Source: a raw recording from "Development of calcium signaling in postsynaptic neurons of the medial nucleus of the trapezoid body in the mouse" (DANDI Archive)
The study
The authors image calcium in brainstem slices from mice aged one day to three weeks, spanning hearing onset (about day 12), while giving transmitter receptor agonists or trains of electrical stimuli. The medial nucleus of the trapezoid body (MNTB) is an auditory relay of glycinergic neurons, each driven by a giant glutamatergic synapse, the calyx of Held.

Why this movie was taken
It is one of many recordings made to compare ages and receptors; it was not chosen for what it shows and may be uneventful. Postnatal day 7 mouse, GABA and glycine applied; times and doses are not stored. Widefield fluorescence of GCaMP (brighter when calcium rises). Left: fluorescence, not corrected for bleaching. Right: dF/F against the first 40 s, roughly corrected for bleaching; black -1.9%, dark grey no change, white +5.6%. Paired light and dark edges there suggest tissue movement, slowly darkening cells may be bleaching, and horizontal bands or uniform shifts may be optical. Motion is not corrected. 0 to 595.1 s in 100 frames (about 6 s apart, every second raw frame); pixels binned 4x4. Scale not recorded; the view may be rotated or mirrored.

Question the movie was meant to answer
Does calcium in MNTB cells at this age change when GABA and glycine are applied, and if so when and in which cells?

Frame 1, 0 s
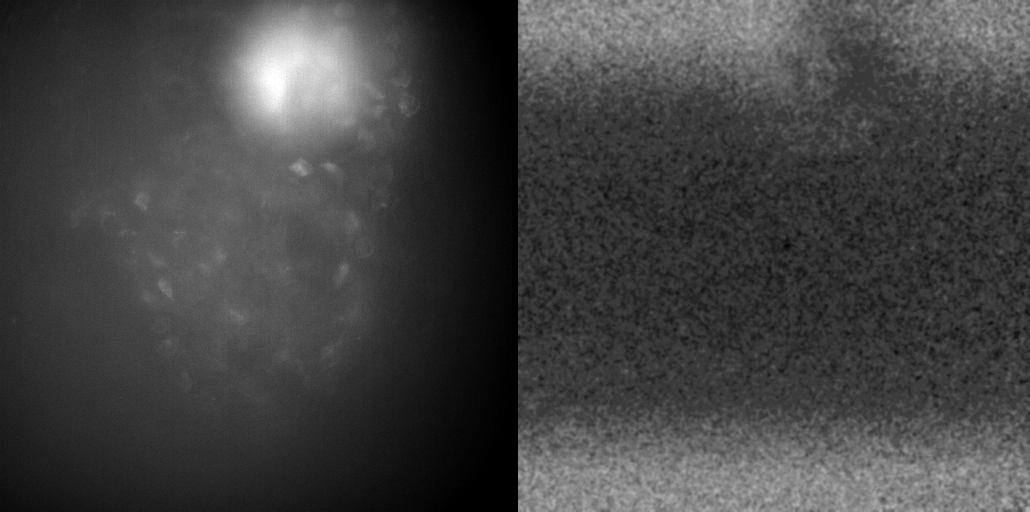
The cells are principal neurons of the MNTB in a slice from a seven-day-old mouse, before hearing onset. Each normally receives one calyx of Held, whose glutamate drives it to fire and release inhibitory transmitter, mainly glycine, onto other auditory brainstem nuclei. The neurons also carry GABA-A and glycine receptors, which are chloride channels, so the effect of an agonist depends on the chloride gradient. In young neurons generally, chloride uptake by NKCC1 outweighs extrusion by KCC2. Chloride then leaves when the channels open, and the depolarization can open voltage-gated calcium channels. As KCC2 takes over, the same transmitters hyperpolarize or shunt the cell and calcium should not rise. Day 7 probably falls near this switch, so neurons may differ.

At the start the neurons appear to be at rest. GCaMP picks out a loose oval group of somata, a few ring-shaped as expected when the indicator stays out of the nucleus. No soma brightens in dF/F; the only local mark is a faint dark spot near the centre, where fluorescence is below its average over the first 40 s, and noise could explain it. The bands across the tissue there are optical, since they ignore cell outlines. The intense blurred patch beside the group is probably out-of-focus indicator or damaged tissue, and its glare could hide responses in nearby cells.

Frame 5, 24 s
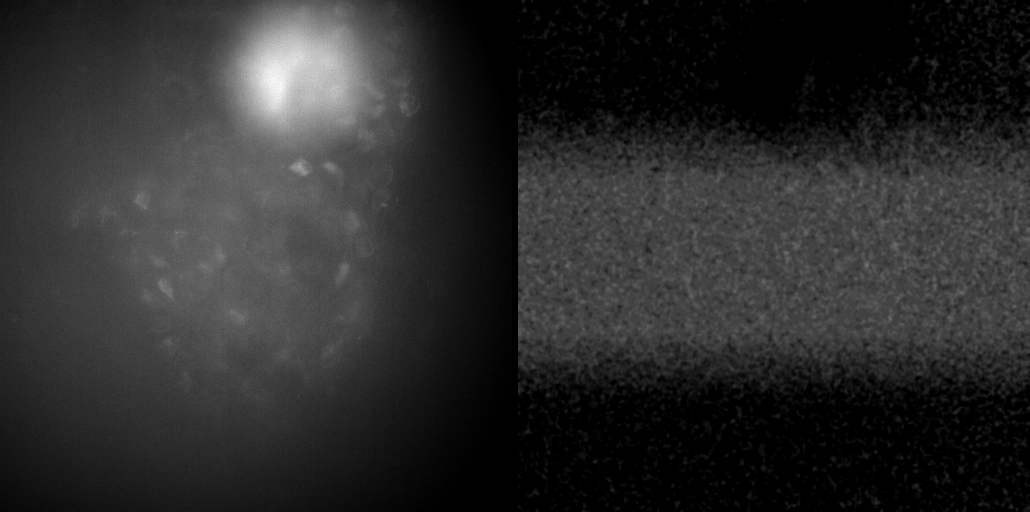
Most MNTB neurons stay at rest through this interval, keeping their shape and relative brightness in the fluorescence. One site may be active: near the centre of the group, where a faint dark spot lay at 0 s, a blurred cell-sized area rises by about 0.4% between 6 and 12 s and stays up to 24 s. The step is close to the noise, so a small calcium rise in a cell below focus is only a possibility. The tissue above and below the centre of the group drops from above to below baseline between 12 and 24 s, but this is optical: its straight edges cross neurons and cell-free tissue alike.

This near-quiet is plausible in a slice. In the intact animal before hearing onset, the cochlea generates bursts of spikes that reach the MNTB through the calyces (PMC8871368), and slicing cuts off that source. Single spikes or brief calcium transients could still fall between these samples or below the noise.

There is no sign yet that GABA or glycine has acted. Because these frames belong to the baseline period, they also cannot tell us which way chloride would flow.

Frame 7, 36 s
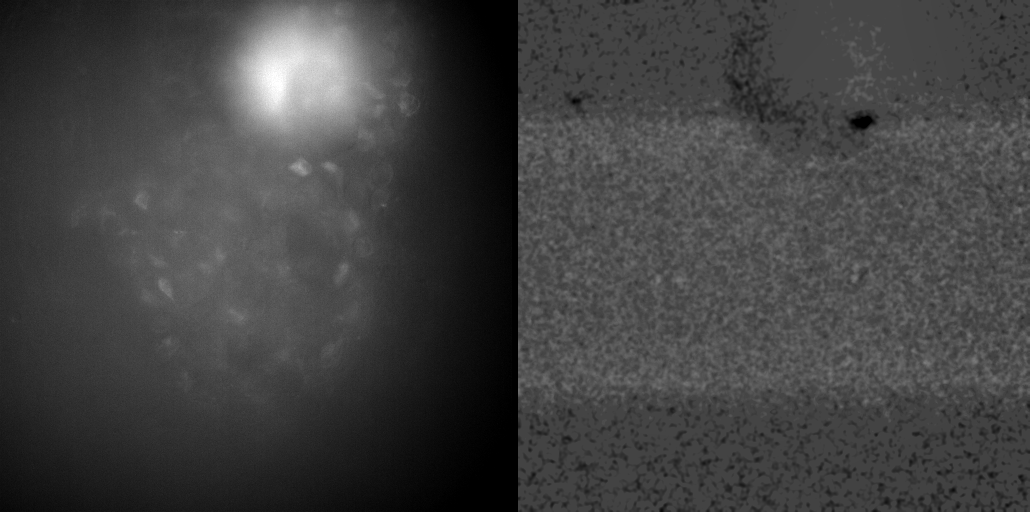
One cell-sized bright body at the lower edge of the blurred patch loses fluorescence abruptly between 24 and 30 s and stays low to 36 s. In the plain fluorescence it is a resolved compact body beside the patch, and it loses over half of its brightness above the surroundings while its neighbours do not change. A fall in calcium in one active cell, such as the end of a burst or plateau, would do this; something opaque passing over it is the main alternative. A weaker spot far outside the group, where no neuron is resolved, also fades by 24 s and may be debris.

The MNTB neurons in the group show no clear rise. The faint central area stays slightly raised. Two of the brighter somata, on opposite sides of the group, carry faint marks in dF/F by 36 s, but these sit at their edges and one pairs light with dark, as a slight shift of the tissue would produce. The dark rim and light flecks on opposite sides of the patch also suggest movement.

The tissue above and below the group recovers toward baseline along straight edges, so that change remains optical. Nothing here indicates that GABA or glycine has acted.

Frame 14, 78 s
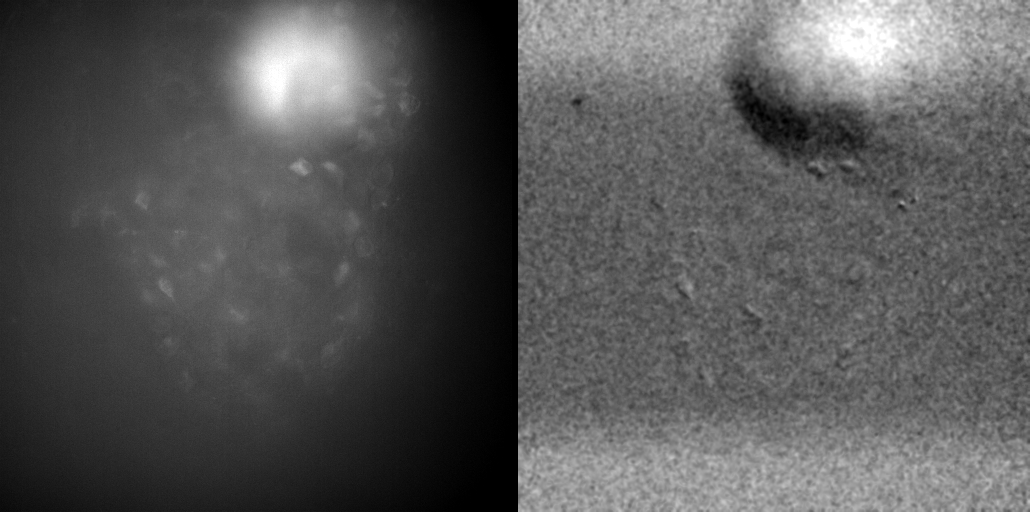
The bright cell-sized body at the edge of the patch switches back on: low to 48 s, it regains its full fluorescence by 54 s and holds it to 78 s. Abrupt loss and recovery to the same level in the same place, while neighbours keep their brightness, fits a cell moving between low and high calcium better than passing debris. The faint central rise ends as it began, dropping by about 0.6% between 66 and 72 s. If real, it was a small plateau of about a minute in a second cell.

The other MNTB neurons show no convincing calcium response; what changes is the position of the tissue. At 60 s a chain of somata down the side of the group nearest the patch shows paired light and dark edges, and these largely fade by 66 s, as if the slice was briefly nudged sideways. By 78 s similar edges mark the two bright cells below the patch and several somata on the opposite side. Calcium entry would fill the cytoplasm rather than outline it.

The patch darkens along one rim and brightens toward the opposite side, so it is probably drifting or changing focus. Activity in one or two single cells does not show that GABA or glycine arrived.

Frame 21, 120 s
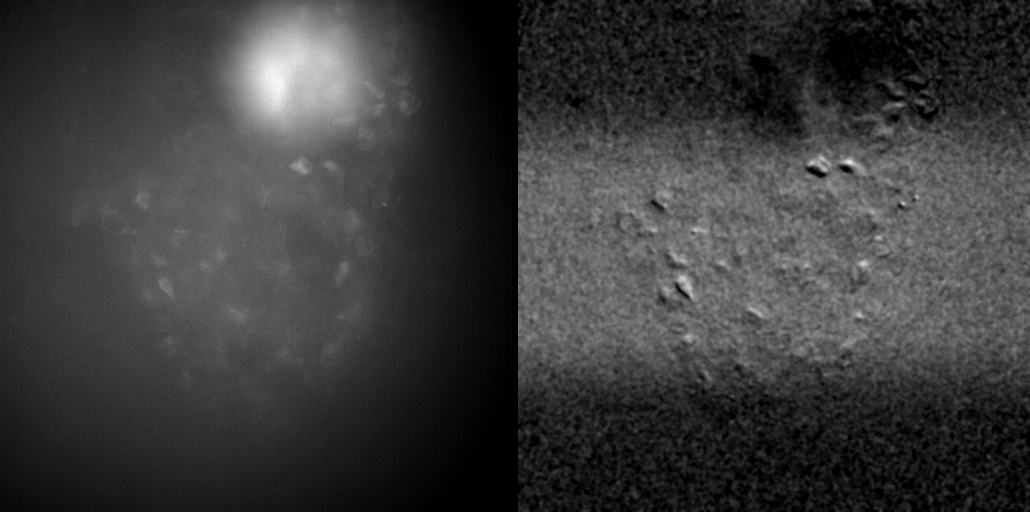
The cell at the edge of the patch dips again, briefly: it loses part of its fluorescence at 96 s and is back by 102 s. This third switch in its calcium signal, again with no change in its neighbours' brightness, suggests repeated activity in one cell rather than a response shared across the nucleus.

The other MNTB neurons show no calcium rise that can be separated from movement. From 96 s, paired light and dark edges sharpen on somata across the group, including the two bright cells below the patch and those beside it. The tissue is drifting slowly in one direction, with a further jump at 120 s. Depolarization by GABA or glycine would raise calcium throughout the cytoplasm, without a dark side.

The least clear case is the elongated soma on the side of the group away from the patch. Its interior looks lighter than baseline from 96 s, but a dark edge accompanies it and its brightness followed with the moving tissue rises only slightly, so the shift explains most of it.

The patch loses most of its light-dark contrast by 90 s, which favours a reversible shift over a lasting calcium change. The abrupt darkening above and below the group at 120 s is optical, since it crosses cells and cell-free tissue alike. Agonist arrival remains unproven.

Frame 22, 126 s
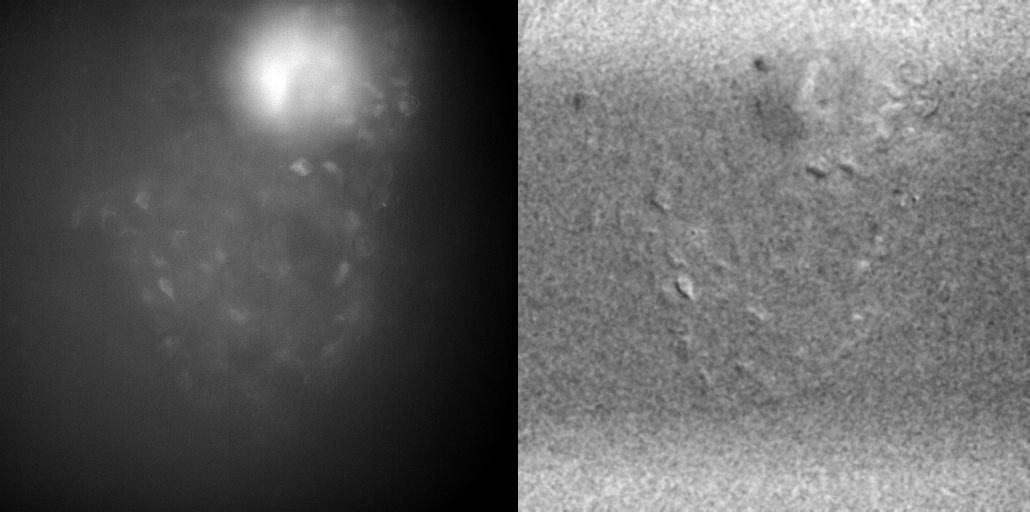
The MNTB neurons still show no clear calcium response, and the tissue has moved partway back. The light and dark edges on the two bright cells below the patch weaken together within 6 s, as expected if the slice relaxes toward its earlier position or focus. The cell at the edge of the patch stays in its bright state.

The elongated soma away from the patch still looks lighter inside but keeps its dark edge. A few small light spots also remain on somata on the opposite side, with little dark pairing. These could be slight calcium rises, but they were present at 120 s and have not grown, so a focus change remains possible. Depolarization by GABA or glycine strong enough to open many calcium channels should give a clearer rise throughout the cytoplasm.

The tissue above and below the group flips from below to above baseline across cells and cell-free areas alike, so this is optical. Neither agonist's arrival nor the direction of chloride flow can be inferred.

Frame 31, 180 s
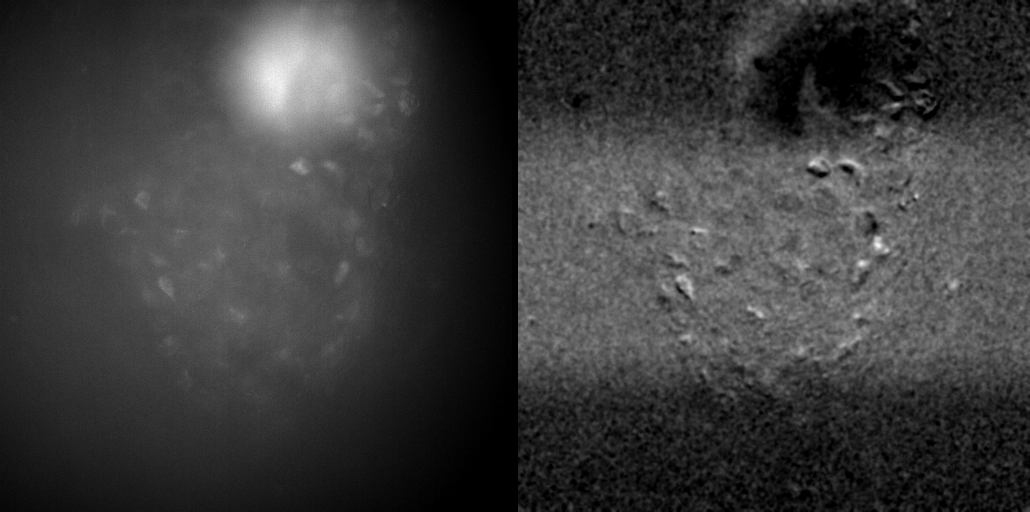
Two cells switch state at the same sample. Between 138 and 144 s a ring-shaped soma on the side of the group nearest the patch brightens by about 2.5%, its hollow interior filling within 6 s, and it stays bright to 180 s. In the same step the cell at the edge of the patch drops to its low level, recovering by 174 s. The tissue hardly moves between these two samples, and total fluorescence over the ring-shaped soma increases, so a shift or refocusing is a poor explanation. Sustained calcium entry or release is likelier; depolarization through GABA-A or glycine receptors with high internal chloride is one possible trigger. But the two cells change in opposite directions and the rest do not join, so a shared agonist effect is not shown.

The soma next to the ring-shaped cell darkens only gradually from about 150 s, a separate change that drift, refocusing or bleaching could cause.

Elsewhere the tissue keeps shifting: light and dark edges return by 132 s on the two bright cells below the patch, then strengthen and persist, so the relaxation at 126 s was only temporary. The patch's sharp darkening at 180 s coincides with an optical drop above and below the group, so it is not evidence of falling calcium.

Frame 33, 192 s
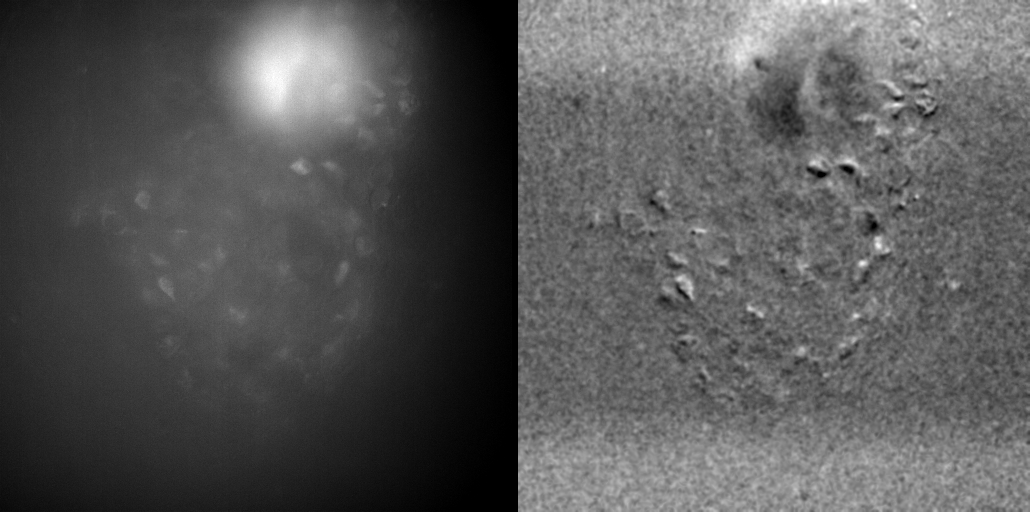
The ring-shaped soma nearest the patch holds its raised calcium signal between 180 and 192 s, about 2% above its starting level, without spreading to other cells. Such a plateau fits sustained calcium entry or slow clearance; its abrupt start argues against the gradual displacement of the slice as its cause. The darkening neighbour remains dark, and the cell at the edge of the patch stays in its bright state.

The other MNTB neurons show no new response. They keep the same light and dark edges, including the two bright cells below the patch and the elongated soma on the side away from it, so the slice is holding its shifted position or focus.

The tissue above and below the group flips from below to above baseline by 192 s, across cells and cell-free areas alike. The patch lightens with it, supporting an optical cause for much of its darkening at 180 s; the dark areas and light rim that remain probably reflect drift or refocusing. There is still no evidence that GABA or glycine has depolarized these neurons as a group, and silence alone cannot show inhibition.

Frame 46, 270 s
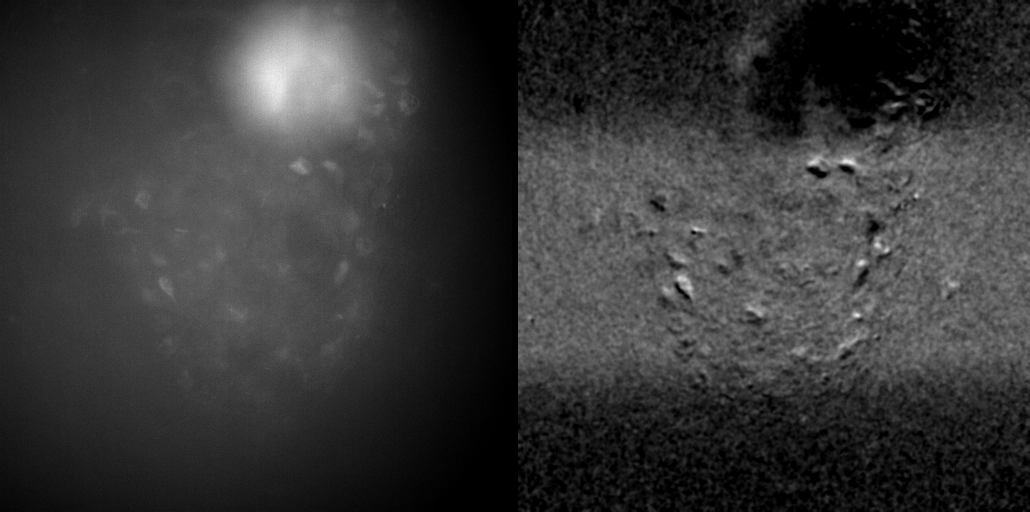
The cell at the edge of the patch switches off once more: bright to 240 s, it loses over half of its fluorescence above the surroundings by 252 s, stays low to 264 s and is starting to recover at 270 s. Its earlier falls lasted about 6 to 30 s, so this looks like irregular cycling of calcium in one cell rather than debris or a drug effect. The ring-shaped cell facing the patch declines slowly from its plateau but remains above its starting level.

The MNTB neurons still show no shared calcium rise; instead, a few become individually darker. A ring-shaped soma on the side of the group away from the patch passes from mixed light and dark edges to mostly dark from about 246 s, and an elongated soma near the ring-shaped cell facing the patch darkens over the same period. Falling resting calcium, as chloride-mediated hyperpolarization might produce, is conceivable. However, only scattered cells change, and light edges persist beside the second, so bleaching or slow drift out of focus is more likely.

The patch darkens steeply only at 270 s, together with tissue above and below the group, so this is probably mainly optical. GABA or glycine action remains unproven.

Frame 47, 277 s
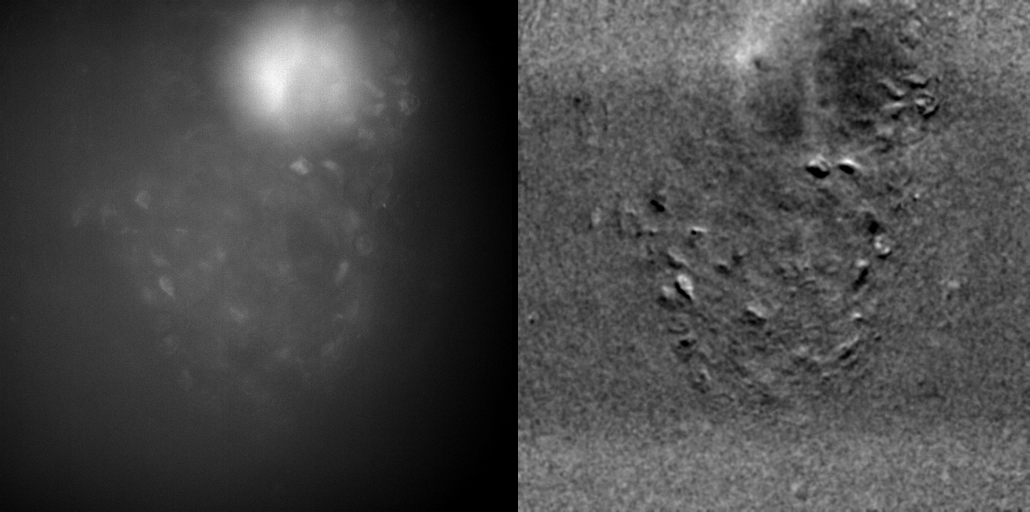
The MNTB neurons show no new calcium response between 270 and 277 s, apart from the cell at the edge of the patch, which continues to recover its fluorescence. The elongated soma on the side away from the patch and the two bright cells below the patch keep almost the same paired light and dark edges, so the slice is still displaced or refocused. The ring-shaped soma that had darkened stays dark. A smaller soma farther along the same side also looks darker, but the whole centre of the group dims slightly at this step, so a fall in its calcium cannot be inferred.

The tissue above and below the group jumps from below to above baseline, across cells and cell-free areas alike. Much of the patch's darkening reverses with it, which supports an optical cause for the 270 s drop; the remaining dark areas and light rim fit slow drift. If GABA or glycine has arrived, it has not raised calcium detectably across these neurons, but the lack of a rise cannot distinguish inhibition from agonist not yet applied.

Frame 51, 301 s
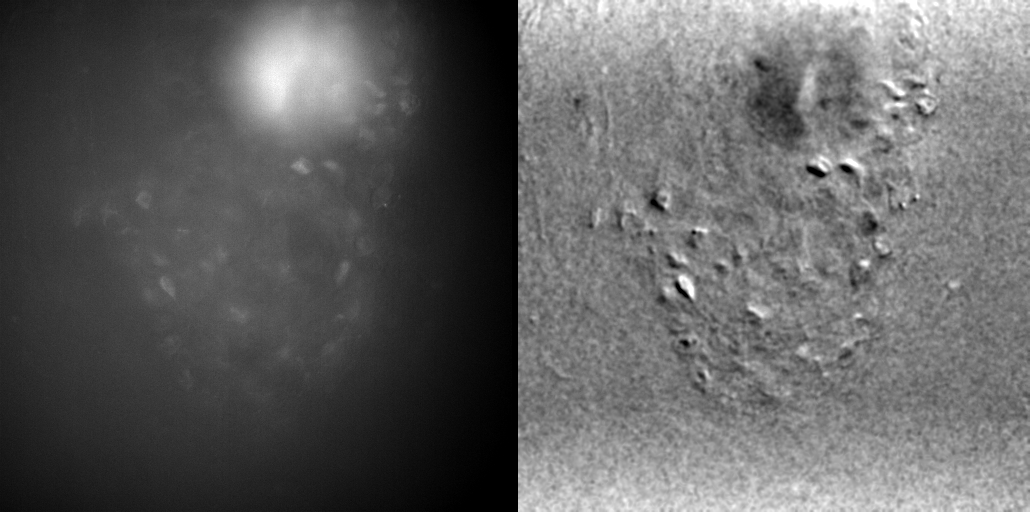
The MNTB neurons show no shared calcium rise; the slice slides sideways. From 289 to 301 s the tissue shifts by its largest sideways amount so far, around a twentieth of a soma's width, and edges strengthen across the group. The whole tissue also brightens gradually in dF/F, but cell-free tissue beyond the group lightens at least as much, so this is probably optical rather than calcium in out-of-focus cells or neuropil.

The cell at the edge of the patch completes its recovery by 283 s, then dips again at 301 s, continuing its own cycle.

Some cells change relative to their surroundings. The elongated soma near the ring-shaped cell facing the patch loses most of its darkness between 283 and 301 s, and the dark ring-shaped soma on the opposite side regains light edges. I listed bleaching as one explanation for both; their recovery makes reversible drift or refocusing likelier. The elongated soma away from the patch looks lighter inside, but its dark edge remains.

The patch's pattern also rearranges, losing its outer light rim while a light streak forms inside, as the movement would produce. Depolarization by GABA or glycine remains unproven.

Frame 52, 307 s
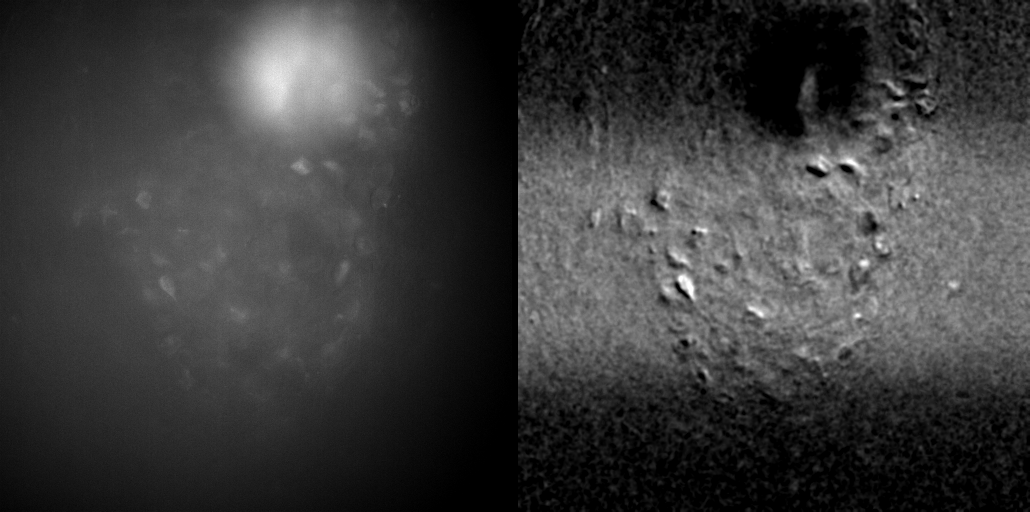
The MNTB neurons show no clear calcium response between 301 and 307 s. The elongated soma on the side away from the patch is still light inside with a dark edge. A soma just above it and another near the middle of the group remain light with little further change, while the two bright cells below the patch keep their paired edges. Sustained calcium entry in a few neurons is possible, but these cells have not brightened together, and the sideways shift, still nearly at its extreme, explains the pattern as well. The cell at the edge of the patch partly recovers from its latest dip.

The tissue above and below the group falls abruptly below baseline, across neurons and cell-free areas alike, and the patch darkens with it, so these drops are optical. The middle of the field stays slightly light, but so does the cell-free tissue beside the group, so this does not show calcium in the neuropil. GABA or glycine action remains unproven.

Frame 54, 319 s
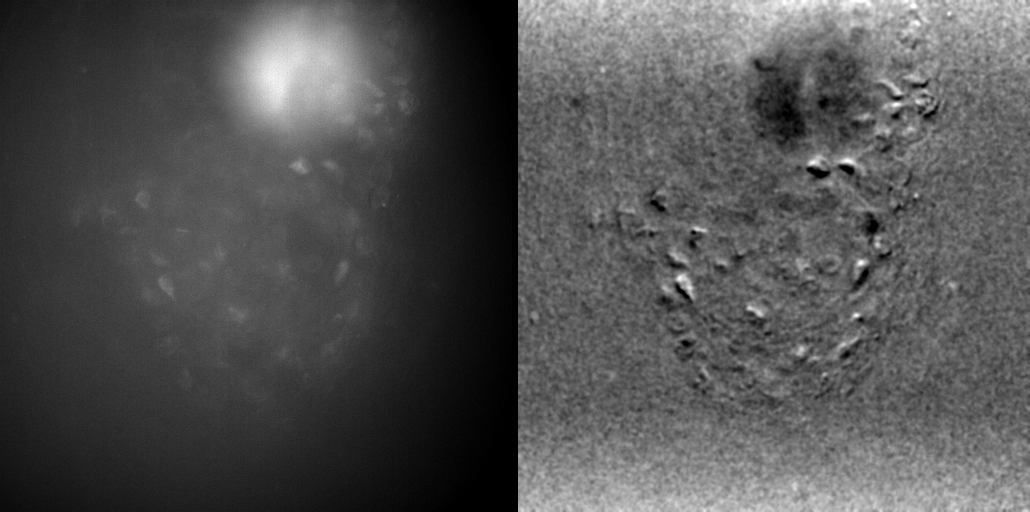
The MNTB neurons still show no calcium rise separable from movement, and the tissue slides back most of the way from its sideways shift, mainly by 313 s. The elongated soma near the ring-shaped cell facing the patch was a light spot above a darker body at 307 s. Its dark part tightens at 313 s, and by 319 s it is a light body with a sharp dark edge. A soma farther down that side changes from mostly dark to a light streak beside a dark edge. Meanwhile, the elongated soma on the opposite side gains a thicker dark edge. Calcium entry in these cells is possible, but changes in their edges together fit displacement or refocusing better. The cell at the edge of the patch flickers once more, slightly lower at 313 s and nearly recovered at 319 s.

The tissue above and below the group stays dark at 313 s, then jumps above baseline at 319 s while the centre dims, across neurons and cell-free areas alike. This is optical, as is much of the patch's lightening. The dimmer centre therefore does not indicate falling calcium or inhibition by GABA or glycine.

